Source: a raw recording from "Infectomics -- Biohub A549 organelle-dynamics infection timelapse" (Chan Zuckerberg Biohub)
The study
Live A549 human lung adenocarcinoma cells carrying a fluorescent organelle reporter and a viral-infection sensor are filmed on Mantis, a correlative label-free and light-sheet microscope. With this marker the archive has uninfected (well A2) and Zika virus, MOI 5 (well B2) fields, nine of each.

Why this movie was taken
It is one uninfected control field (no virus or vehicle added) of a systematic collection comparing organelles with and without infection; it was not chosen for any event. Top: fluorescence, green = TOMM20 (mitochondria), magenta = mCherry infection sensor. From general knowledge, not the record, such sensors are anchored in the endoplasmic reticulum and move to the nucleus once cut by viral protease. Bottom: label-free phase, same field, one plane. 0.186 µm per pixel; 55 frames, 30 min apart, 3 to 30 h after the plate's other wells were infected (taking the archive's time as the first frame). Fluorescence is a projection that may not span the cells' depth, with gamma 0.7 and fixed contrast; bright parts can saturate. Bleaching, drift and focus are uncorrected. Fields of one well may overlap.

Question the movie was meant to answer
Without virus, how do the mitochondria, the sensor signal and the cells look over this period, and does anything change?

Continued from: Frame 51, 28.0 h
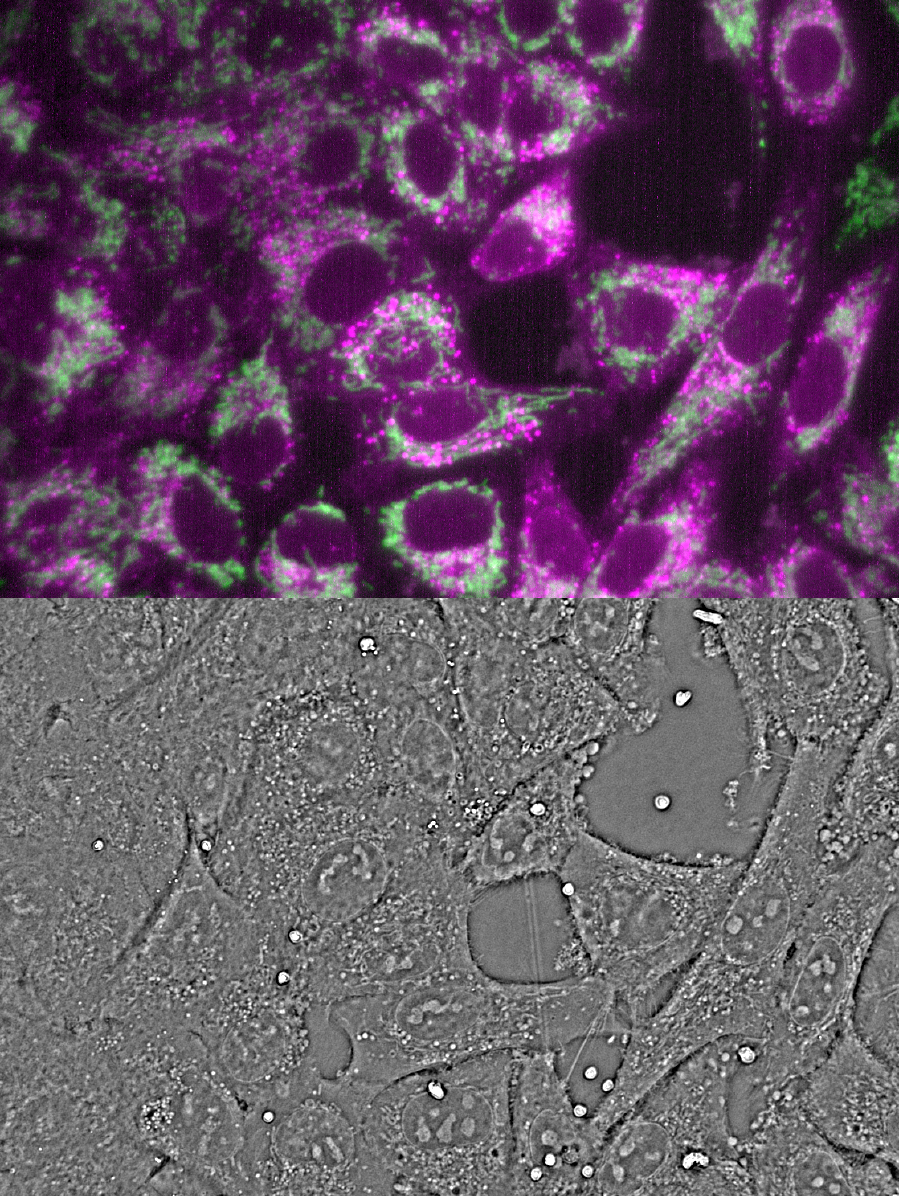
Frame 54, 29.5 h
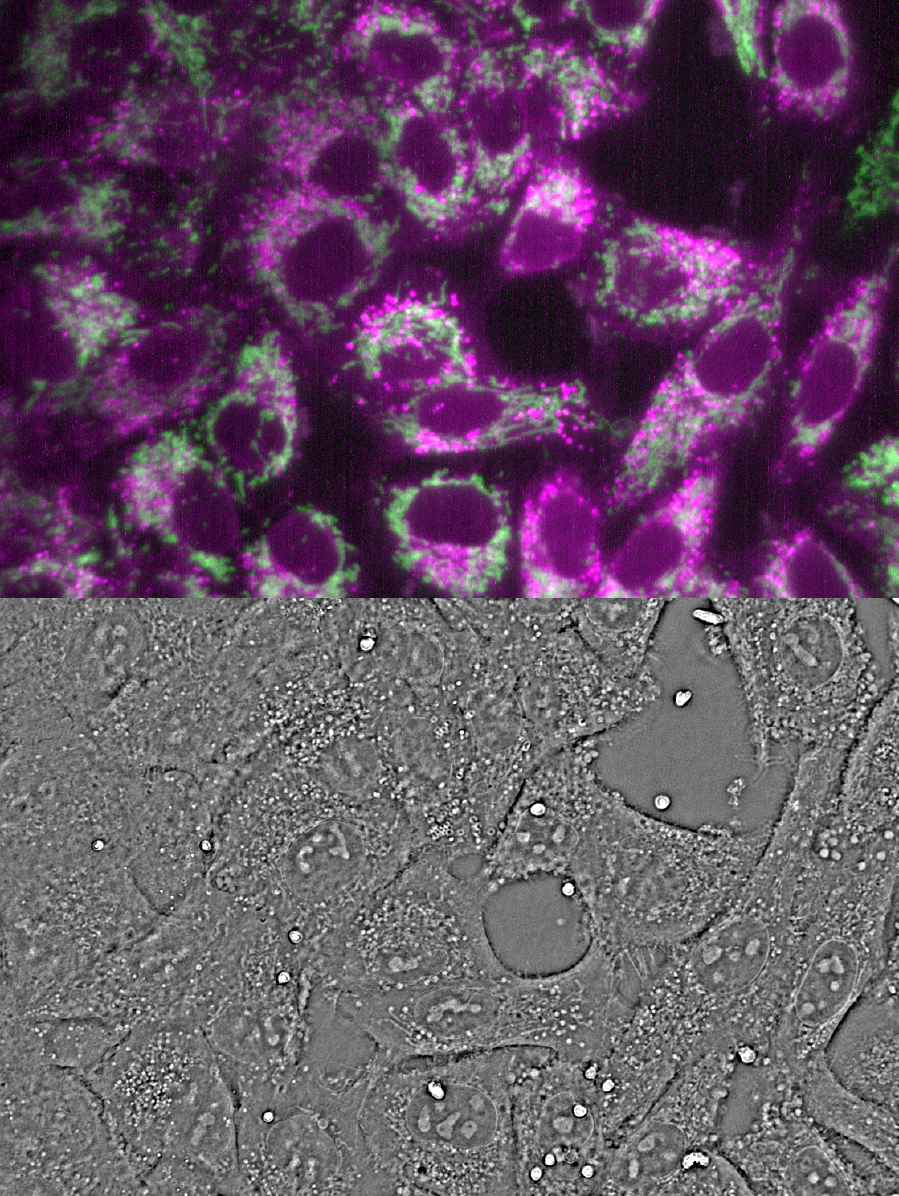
The tenth pair's daughters finally lose their tether, about 3.5 h after dividing. At 28.0 h straight strands still join them across the smaller and lower gaps. By 28.5 h only a shortened strand with a knobbed free end hangs into the smaller gap, and by 29.0 h it is gone. This fits abscission, or mechanical breakage, followed by recoil. The lower daughter's pointed top draws in and its nucleus rounds over the same period, as released tension would allow.

The lower gap shrinks to small slivers by 29.0 h as neighbours spread over it, with wavy mitochondrial tubules reaching past the horizontal cell's tip and the spindle-shaped cell broadening. The smaller gap only changes from square to round, probably through contractile tension along its margin, with little closure.

The cell whose mitochondria overlap its nucleus stays spread, so mitotic entry now looks unlikely. No new division appears. Interphase networks remain tubular and no nucleus fills with mCherry, so the uninfected baseline persists after 26 h of proliferation and migration.

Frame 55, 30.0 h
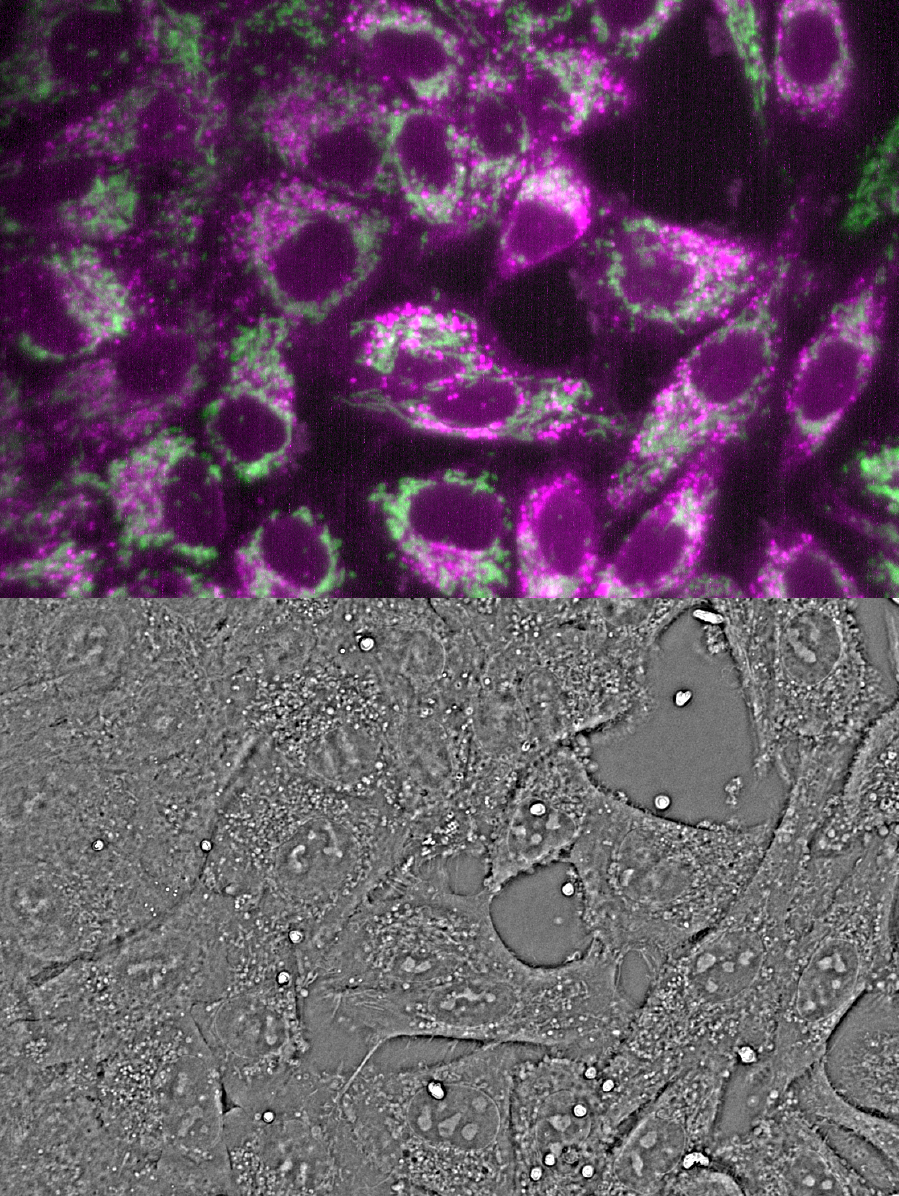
The horizontal cell pulls its lower margin inward, so contraction locally outpaces spreading. Fine straight fibres, probably retraction fibres still anchored to the substrate, span the widened strip of bare substrate below it. Its nucleus shifts about 2 to 3 µm toward the cell above, crowding the two together, while thin mitochondrial tubules trail from its rear. The oval sliver left near its tip in the lower gap widens again to about 20 µm², and a second small opening widens just above the rounded gap, which itself shrinks by roughly a fifth. Spreading and tension thus pull the sheet both ways within half an hour.

In the small cell to the left, a loop of mitochondria that overlapped the nucleus at 29.5 h is gone, leaving a smooth nuclear outline; the network probably slid aside, which supports not reading such overlap as mitotic entry.

No new division is visible. Networks stay largely tubular and no nucleus fills with mCherry, so the uninfected culture ends with reversible rearrangement and continued growth, but no cleavage-like response.

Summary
A549 cells spread on lamellae, probably actin-driven, pull on one another and divide, while TOMM20-labelled mitochondria follow cell shape, probably along microtubules and through fission and fusion. From 3 to 7 h the cells close clefts and rearrange as an incomplete sheet. The first mitosis is seen at 7.5 to 8 h and the second at 12.5 to 13 h. Ten more clear ones follow between 15 and 27 h, two at 22 h and four at 24 to 27 h, plus several probable ones cut by the field's edge. Each dividing cell rounds, its mitochondria usually appear as short pieces, and its daughters rebuild perinuclear networks, usually within hours; one pair beside the gap recovers only by 20 h.

Rounding and retraction repeatedly re-expose substrate that spreading covers. The large gap shrinks, from about 1000 µm² at 13 h to under 600 µm² at 30 h, but never closes, and new openings appear around the 25 h divisions, some persisting or reopening by 30 h. Shared jumps of several micrometres, such as those at 6 to 8 h, are stage drift, not migration. The sensor stays as diffuse haze plus puncta, and no nucleus fills with mCherry.

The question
Largely answered for this field. Without virus, interphase mitochondria remain largely tubular, from perinuclear crescents and rings at 3.0 h to networks at 17.5 and 30.0 h. The sensor stays hazy and punctate, with no cleavage-like nuclear filling at any time checked; in an infected field of the same plate, filled nuclei are obvious from 12 to 15 h on, so the sensor can report cleavage and its silence here is informative. The cells do change: they migrate, divide (8.0, 13.0, 20.0, 22.0, 25.0 and 27.0 h) and become more crowded and granular. Some compact cells have brighter sensor at the end, in cytoplasm and nucleus alike.

Slow intensity trends are not secure, because focus, depth and bleaching are uncorrected. Both reporters dip at about 11 to 12 h and recover after 24 h, and other fields do the same. Faint nuclear haze could be overlying cytoplasm. One field cannot represent the well.

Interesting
1. Sister cells stay tethered while migrating. The ring cell's daughters keep a strand for about 2 h (13 to 15 h) and the tenth pair for about 3.5 h (25 to 28.5 h). In HeLa cells, tension from daughters moving apart delays abscission (PMC9730121), so migration may prolong the link here. A long-lived link is fairly certain; its identity as a midbody bridge is less so. Tubulin and CEP55 or ESCRT-III imaging, with contractility inhibited, would test this.

2. Daughters respread into the parent's old shape, along its former tail (25 to 26.5 h). Adhesions and retraction fibres retained through mitosis guide this in other cells (PMC7614879), though open space could too. I am moderately sure. Live integrin or paxillin imaging and micropatterned substrates would separate these.

3. Phase granules and sensor puncta are more numerous by 30 h, but on different schedules. Granules rise gradually from about 12 h as cells multiply. Puncta fall at 12 h, stay low until 24 h, then rise as TOMM20 sharpens and brightens too, and as the other fields change, so focus or imaging explains much of that step. Crowding, nutrient depletion, light stress or mCherry building up in lysosomes could add to it. Counting both per cell in focus-matched stacks with LysoTracker and a lipid dye, with medium-change and unilluminated controls, would test it.

